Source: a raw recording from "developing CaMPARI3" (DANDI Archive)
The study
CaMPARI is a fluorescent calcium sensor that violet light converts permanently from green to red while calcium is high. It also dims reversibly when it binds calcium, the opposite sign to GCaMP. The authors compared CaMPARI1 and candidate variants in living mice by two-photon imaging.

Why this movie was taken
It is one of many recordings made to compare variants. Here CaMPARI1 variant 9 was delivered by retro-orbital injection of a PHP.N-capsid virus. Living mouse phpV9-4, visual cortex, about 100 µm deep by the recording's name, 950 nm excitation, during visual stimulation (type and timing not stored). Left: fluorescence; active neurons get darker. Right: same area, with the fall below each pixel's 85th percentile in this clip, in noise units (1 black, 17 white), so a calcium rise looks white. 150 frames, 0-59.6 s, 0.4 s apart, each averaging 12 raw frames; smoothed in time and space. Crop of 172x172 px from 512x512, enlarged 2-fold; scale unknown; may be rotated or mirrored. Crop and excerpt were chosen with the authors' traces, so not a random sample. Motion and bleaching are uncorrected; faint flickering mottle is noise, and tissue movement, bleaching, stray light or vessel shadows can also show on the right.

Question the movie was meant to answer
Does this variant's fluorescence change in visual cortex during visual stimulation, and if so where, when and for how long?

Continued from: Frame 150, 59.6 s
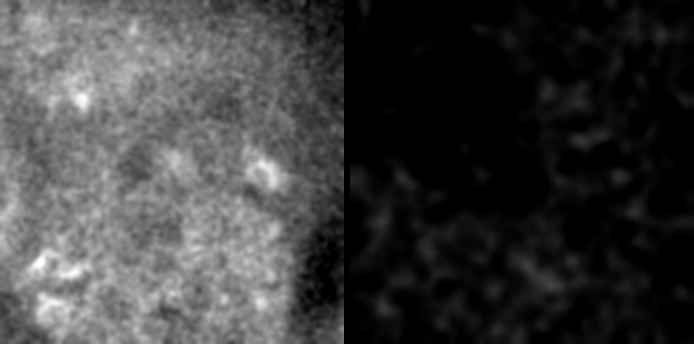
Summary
Neurons here carry CaMPARI1 variant 9, which dims when calcium enters through voltage-gated channels and NMDA receptors and brightens as pumps clear it. From 0 to about 24 s most of the tissue stayed near its bright level, apart from one weakly dimmed zone over a pale upper soma and its neuropil. Dimming began at the margin at about 24.4 s and in the upper neuropil at about 25 s, paused near 26 s, then deepened to about 17% by 28.4 s over an area three to four cell bodies across. It was much weaker by 33.2 s and near baseline by about 41 s, with no comparable repeat.

The dimming grew almost together across the patch but recovered in sequence, by half at about 30.5 s around the pale soma and at 33-34 s toward the compact soma. The pale soma then stayed about 12% brighter than at 16-24 s. If calcium is the cause, many dendrites and axon terminals shared input, then cleared it at different times or carried slowly recovering sensor. The compact bright soma never clearly dimmed.

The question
The movie answers partly. Fluorescence does change: one regional dimming in the upper neuropil begins at about 25 s, peaks near 28.4 s, persists weakly at 33.2 s and is absent from that region at 59.6 s. Its restriction to one region argues against uniform bleaching, and cells stayed in place, so sideways movement is not the cause. Whether calcium caused it is unsettled. A deeper recording from the same mouse shows a clearer calcium-like signal, one soma dimming by a third with only 1-2% change around it. Here somata, neuropil and a bright punctum all faded together, and the brightness afterwards did not match the brightness before, which also suits shade or a small local change in depth. Visual gratings lower even GFP fluorescence in visual cortex, probably through blood blocking light (PMC12119086), so a stimulus could dim this sensor's image without calcium. The dark gap in this plane did not change width, so the vessel would have to lie above. The patch reaches the crop's edge, so its full extent is unseen. Without stimulus times or a repeat, the clip cannot show a visual response, and one selected excerpt cannot rank this variant.

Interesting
1. The neuropil dims without the compact soma. Local or long-range axons may deliver input that fails to fire this cell. A poorly responding sensor is less likely, because a soma in the same mouse dimmed strongly in another recording. Confidence is low to moderate. Repeated stimuli with somatic recording, or axon-targeted and soma-targeted sensor, would test this.

2. The main dimming rises in about three seconds, falls to half about four seconds after its peak and needs more than ten to end. Purified CaMPARI1 releases calcium with a half-time near 2.4 s (PMC6202339), so sensor release could supply part of this; fading input or a relaxing vessel could do the rest. I am fairly sure of the asymmetry, not its cause. Brief evoked spike trains would measure variant 9's kinetics; a calcium-insensitive second fluorophore and labelled plasma would expose focal and vascular changes.

3. Recovery moves across the patch toward the compact soma, and a diffuse dimming also crosses the field in a recording from another mouse with this variant. A visual stimulus sweeping over the retinotopic map could do this, as could moving shade. Confidence in the order is good, in the cause low. Stimulus timing and a calcium-insensitive control would separate these.

